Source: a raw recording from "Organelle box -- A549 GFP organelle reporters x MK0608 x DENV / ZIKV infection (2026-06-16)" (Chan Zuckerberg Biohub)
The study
Live A549 human lung adenocarcinoma cells, each well carrying one GFP organelle marker and one mCherry virus reporter, are filmed in 3D on a spinning-disk confocal, with or without dengue or Zika virus, and with the antiviral MK-0608 (blocks viral genome replication) or DMSO.

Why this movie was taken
It is one field of well B2, uninfected with 30 µM MK-0608, a control for the drug without virus. Companion wells are uninfected with DMSO and dengue-infected with DMSO or drug. Top left: GFP-TOMM20 (mitochondrial outer membrane). Top right: label-free phase, one plane. Bottom left: mCherry pAL40, a dengue infection sensor; from general knowledge, such sensors sit in the endoplasmic reticulum and move to the nucleus when cut by viral protease. Bottom right: merge, GFP green, mCherry magenta. Four frames, at 0, 6, 12 and 18 h after the first; 0.353 µm per pixel. GFP is a maximum projection that may not span the cells' depth; fluorescence is reduced in size, gamma 0.7, fixed contrast, and bright parts can saturate. Bleaching, drift and focus are uncorrected. Cells can move, divide or detach unseen between frames.

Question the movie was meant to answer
In uninfected cells given the drug, do the mitochondria, the sensor's location and brightness, or cell number and shape change over 18 h, and if so how?

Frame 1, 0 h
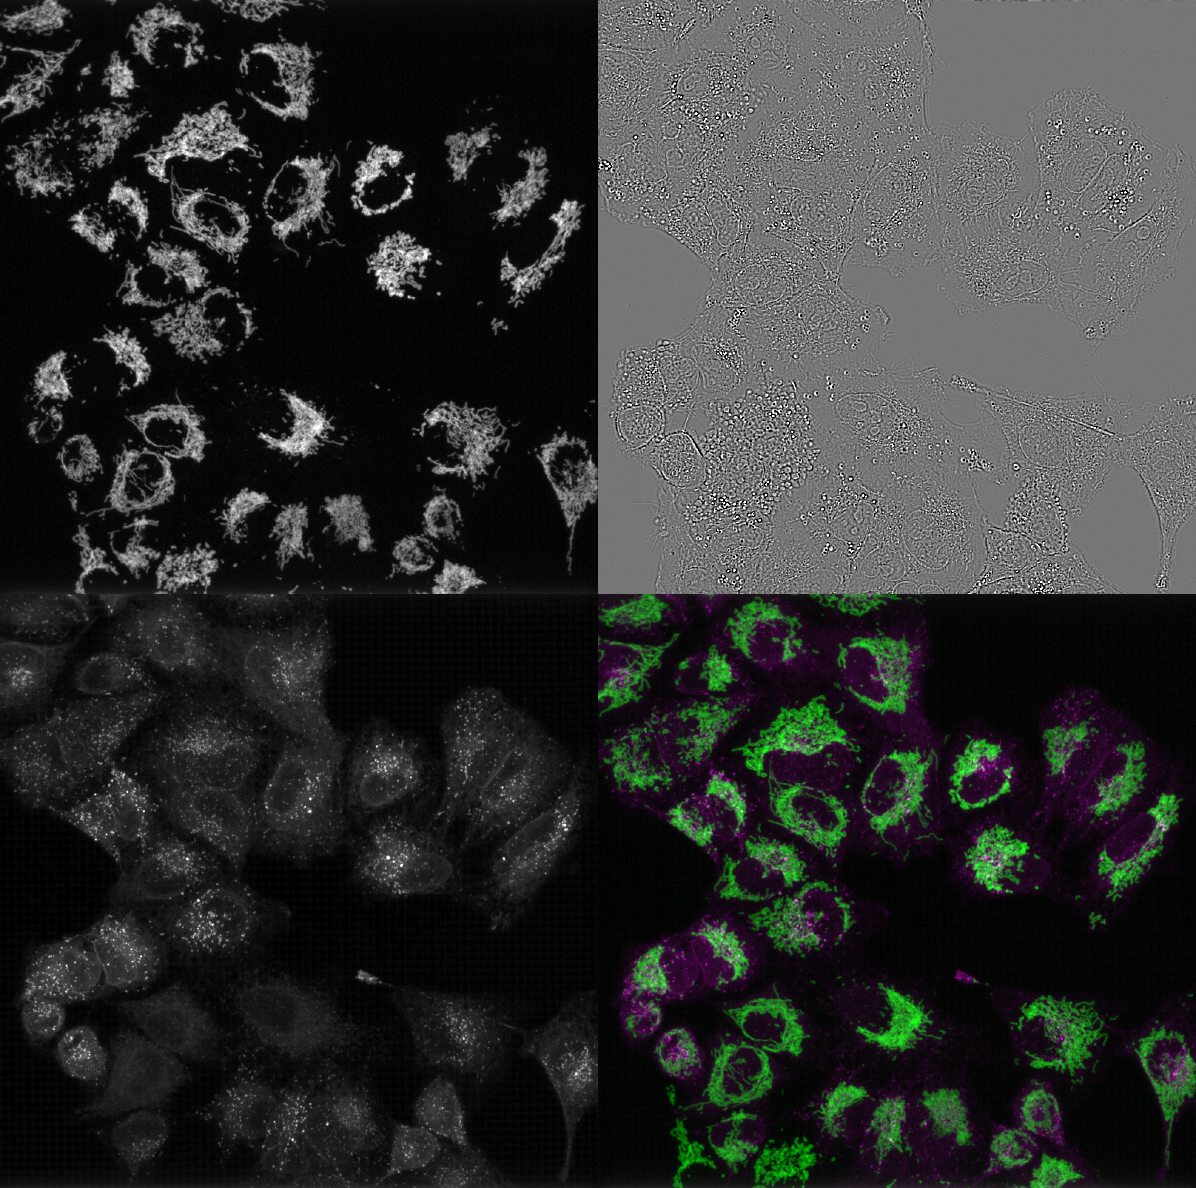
These A549 cells are lung epithelial tumour cells growing as a patchy, subconfluent sheet, and with no virus present the question is what the drug alone does to them. TOMM20, a receptor of the outer-membrane protein import complex, outlines mitochondria, whose shape reflects the balance of fusion, fission and transport along microtubules. The pAL40 sensor should stay outside the nucleus without viral protease. MK-0608 is a nucleoside analogue that stops the viral polymerase; some related ribonucleosides are also used by mitochondrial RNA polymerase, so mitochondria are a sensible place to look for off-target harm.

At this first time point most cells hold tubular mitochondria, packed around the nucleus and often heaped on one side, with thin tubules reaching outward. A few cells differ, including one whose nucleus is ringed by short, thick mitochondria. The sensor forms a faint cytoplasmic haze with a rim around some nuclei, as expected for endoplasmic reticulum, plus perinuclear puncta that are probably lysosomes, where mCherry survives degradation. No nucleus clearly stands out as sensor-filled, and expression varies between cells. Most cells are flat and spread, a few at the left are compact, and many contain refractile vesicles, possibly lipid droplets or vacuoles. How long the drug had been present is not stated, so this is a reference point rather than an untreated state.

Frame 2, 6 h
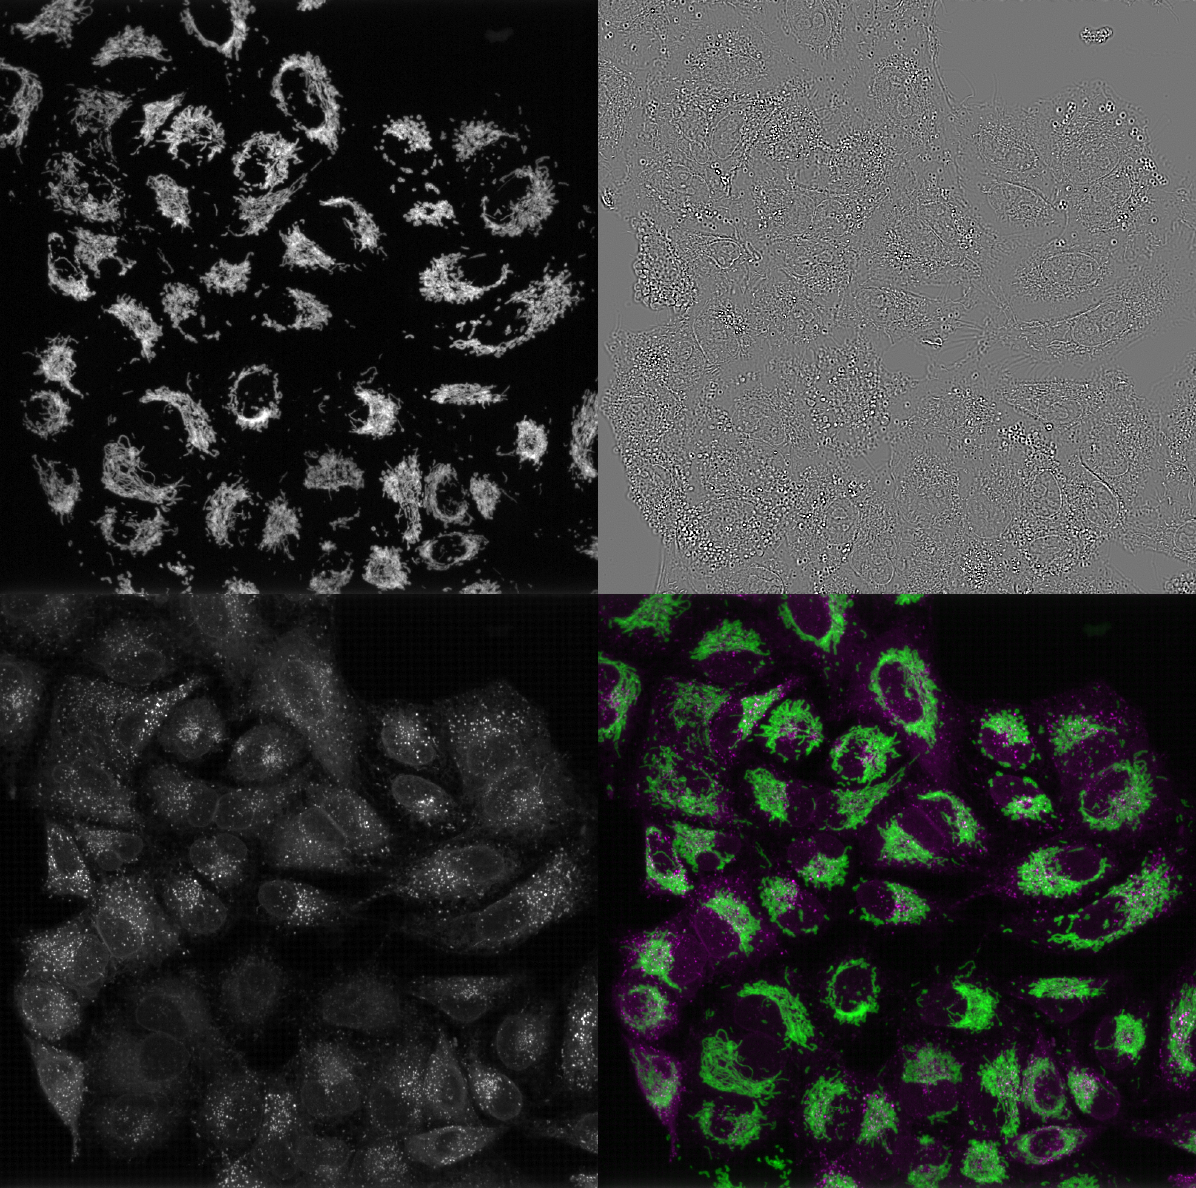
The uninfected cells keep moving and probably dividing under the drug: about 50 cells with their own mitochondrial cluster lie in the field, against about 38 at 0 h, and they now occupy most of the central gap, cutting open ground from roughly 18% to 8% of the field. Migration into the field could add to this count. Two rounded cells on the left free edge appear to have flattened and spread, as cells do after mitosis, though this was not followed. Several close pairs look like recent sisters, including a central pair with a straight shared border and mitochondria heaped on opposite sides. Where the cell with short, thick mitochondria sat, two smaller neighbours now carry similar organelles, each with a little over half its TOMM20 signal. They are probably daughters that inherited that state, but another cell nearby also had shortish mitochondria at 0 h, and six hours is too long to trace them with certainty.

Most other cells keep tubular mitochondria, some very long, with scattered short pieces at their edges, so the drug has not caused general fragmentation or loss of TOMM20. The sensor remains a cytoplasmic haze with puncta and nuclear rims; some compact cells show hazier nuclei, which overlying cytoplasm could explain, but none is convincingly sensor-filled. A refractile clump with faint TOMM20 signal, absent from that cell-free area at 0 h, may be debris from a dead cell.

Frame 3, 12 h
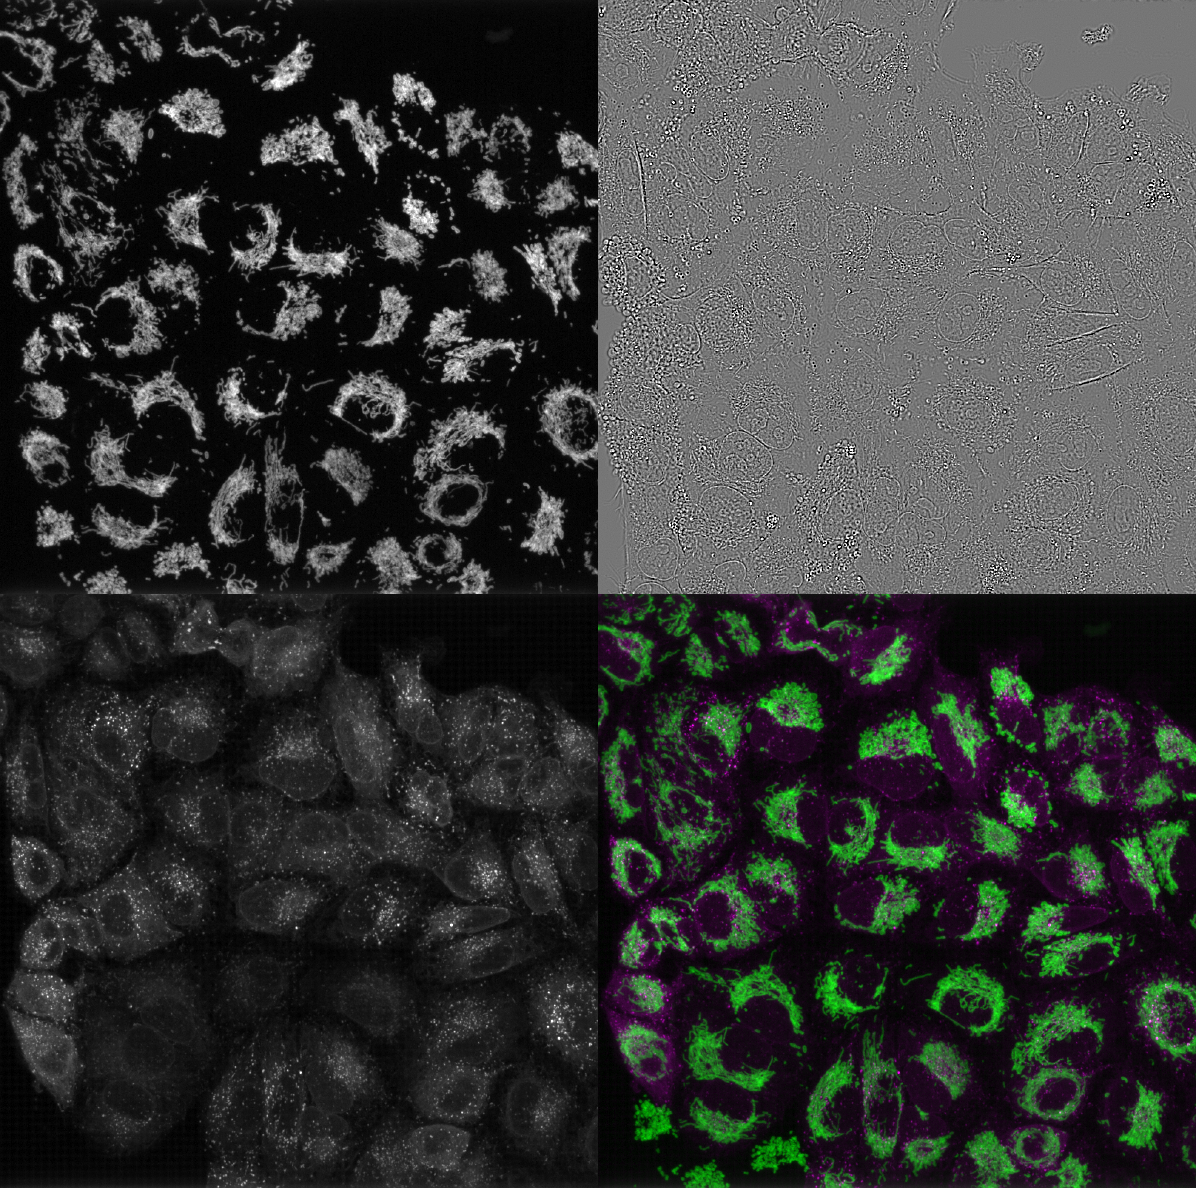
The sheet keeps growing and spreading under the drug: cells have closed the central gap and pushed the upper right margin outward, leaving only about 3% of the field open. About 62 cells replace about 50 at 6 h. At the top of the sheet, two compact cells joined at a narrow waist have mitochondria drawn out along their edges and meeting at the waist, and a nucleus in each half; they are probably daughters finishing cytokinesis or just separated. Near the free margin, several compact clusters occupy the area of two broad cells, probably through division, though arrivals are possible.

Mitochondria remain mostly tubular, from dense perinuclear crescents to parallel tubules in one stretched cell, so TOMM20 shows no general fragmentation or loss. The two neighbours with short, thick mitochondria, probably the same pair, have moved apart with that morphology intact. Its persistence without obvious spread favours a cell-specific state over a progressive drug effect.

The sensor still leaves nuclei comparatively dark, keeping its haze, rims and puncta, with no convincing nuclear shift. The unmoved refractile clump strengthens the case for debris.

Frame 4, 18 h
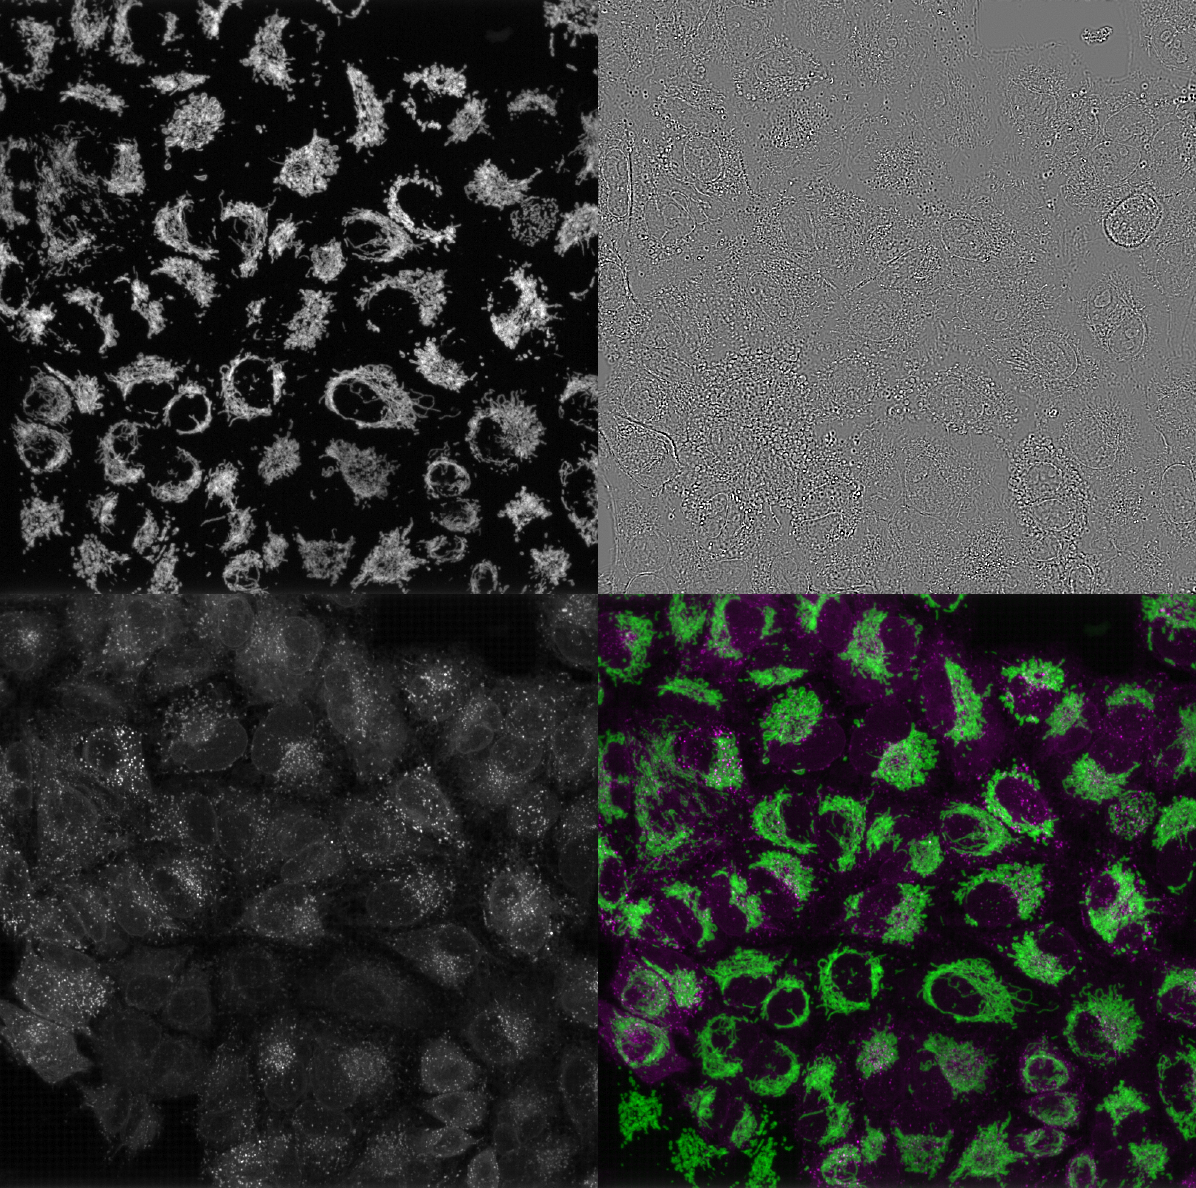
The uninfected cells are still dividing under the drug, and one is probably caught in mitosis: near the right edge a rounded, refractile cell holds short mitochondria scattered evenly through it, and its sensor outlines no nucleus, as expected once the nuclear envelope has broken down. In other cells, mitotic kinases drive mitochondrial fission, helping the organelles reach both daughters (PMC8595210), so this fragmentation is probably cell-cycle related, not toxic. Cells with their own mitochondrial cluster rise from about 62 to about 72, and open ground falls to about 1% of the field. Small, close-packed cells toward the bottom, including a mirror-like pair with a straight shared border, are probably recent daughters. Cells also close in around the unmoved debris, though migration may contribute.

Most interphase cells keep tubular networks as crescents, rings or long looping tubules. The two with short, thick mitochondria appear to persist, one now with a broad crescent, still without general spread.

The sensor keeps its haze, rims and puncta, with no clear nuclear shift; where it is expressed, its haze is within about 10% of the 0 h level. Some lower-left cells carry TOMM20 but almost no sensor, so sensor-dark areas need not be empty. Over 18 h, growth and crowding dominate; this field alone cannot exclude a mild slowing.

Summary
A549 lung tumour cells grow as a migrating, dividing sheet, with mitochondria carried along microtubules and reshaped by fusion and fission. At 0 h the uninfected, drug-treated sheet was patchy; most cells held tubular mitochondria, marked by TOMM20, heaped beside or around the nucleus. The pAL40 sensor formed a cytoplasmic haze with nuclear rims, consistent with endoplasmic reticulum, and puncta that are probably lysosomes. By 6 h cells had entered the central gap, by 12 h they had closed it and advanced the upper right margin, and at 18 h they had closed in around stationary debris; open ground fell from about 18% to 8%, 3% and 1% of the field. Cells counted by their mitochondrial clusters rose from about 38 to 50, 62 and 72. Division and migration probably both contributed, since near-doubling in 18 h is fast for A549 (about 24 h in one report, PMC7781920). A waisted pair at 12 h is probably finishing or just past cytokinesis, and a rounded cell at 18 h, with short, evenly scattered mitochondria, is probably mitotic. Tubular mitochondria and a non-nuclear sensor prevailed throughout.

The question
The movie answers this partly. Comparing all four frames, mitochondria show no general fragmentation, swelling or loss of TOMM20; the few exceptions are local. The sensor shows no convincing nuclear shift, and its haze stays within about 10% where it is expressed. A dengue-infected DMSO field filled its nuclei brightly by 18 h, so a comparable shift would have been seen, though small ones could be missed. Cell number clearly rises, and cells become more crowded, some smaller and closer packed, without widespread rounding or detachment. Gross toxicity is therefore unlikely over this window. Two uninfected DMSO fields showed similar mitochondria and grew roughly 1.7-fold, against 1.9-fold here, so nothing points to a strong slowing; so few fields, with different starting densities, cannot exclude a mild one. Normal mitochondrial shape does not prove normal respiration or mitochondrial transcription.

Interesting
1. A cell with short, thick mitochondria at 0 h is followed by two such neighbours at 6 to 18 h. Daughters may have inherited a fission-biased or stressed state, or TOMM20 may be overexpressed. At 6 h each held a little over half the first cell's TOMM20 signal, which fits division; persistence is fairly sure, lineage only probable. Some cells in a DMSO field also have short mitochondria, so the drug is not needed. Frames every 10 minutes and a membrane-potential dye would test this.

2. At the left, a broad area holds dim, widely dispersed mitochondria in every frame, unlike the compact heaps elsewhere. Sensor-outlined nuclei show more than one cell there from 0 h, so overlapping flat cells explain at least part of it; one could still be polyploid or senescent. A DMSO field holds a similar broad, dim cell, again arguing against a drug effect. DNA and membrane stains with senescence-associated β-galactosidase would distinguish these.

3. A lower-left patch stays sensor-poor although its cells carry TOMM20. Related cells may have silenced or lost the reporter, so infection there could be missed. The patch is clear, clonality a guess. Sorting dim cells, measuring reporter DNA and transcripts, then infecting them with viral-antigen staining would test it.

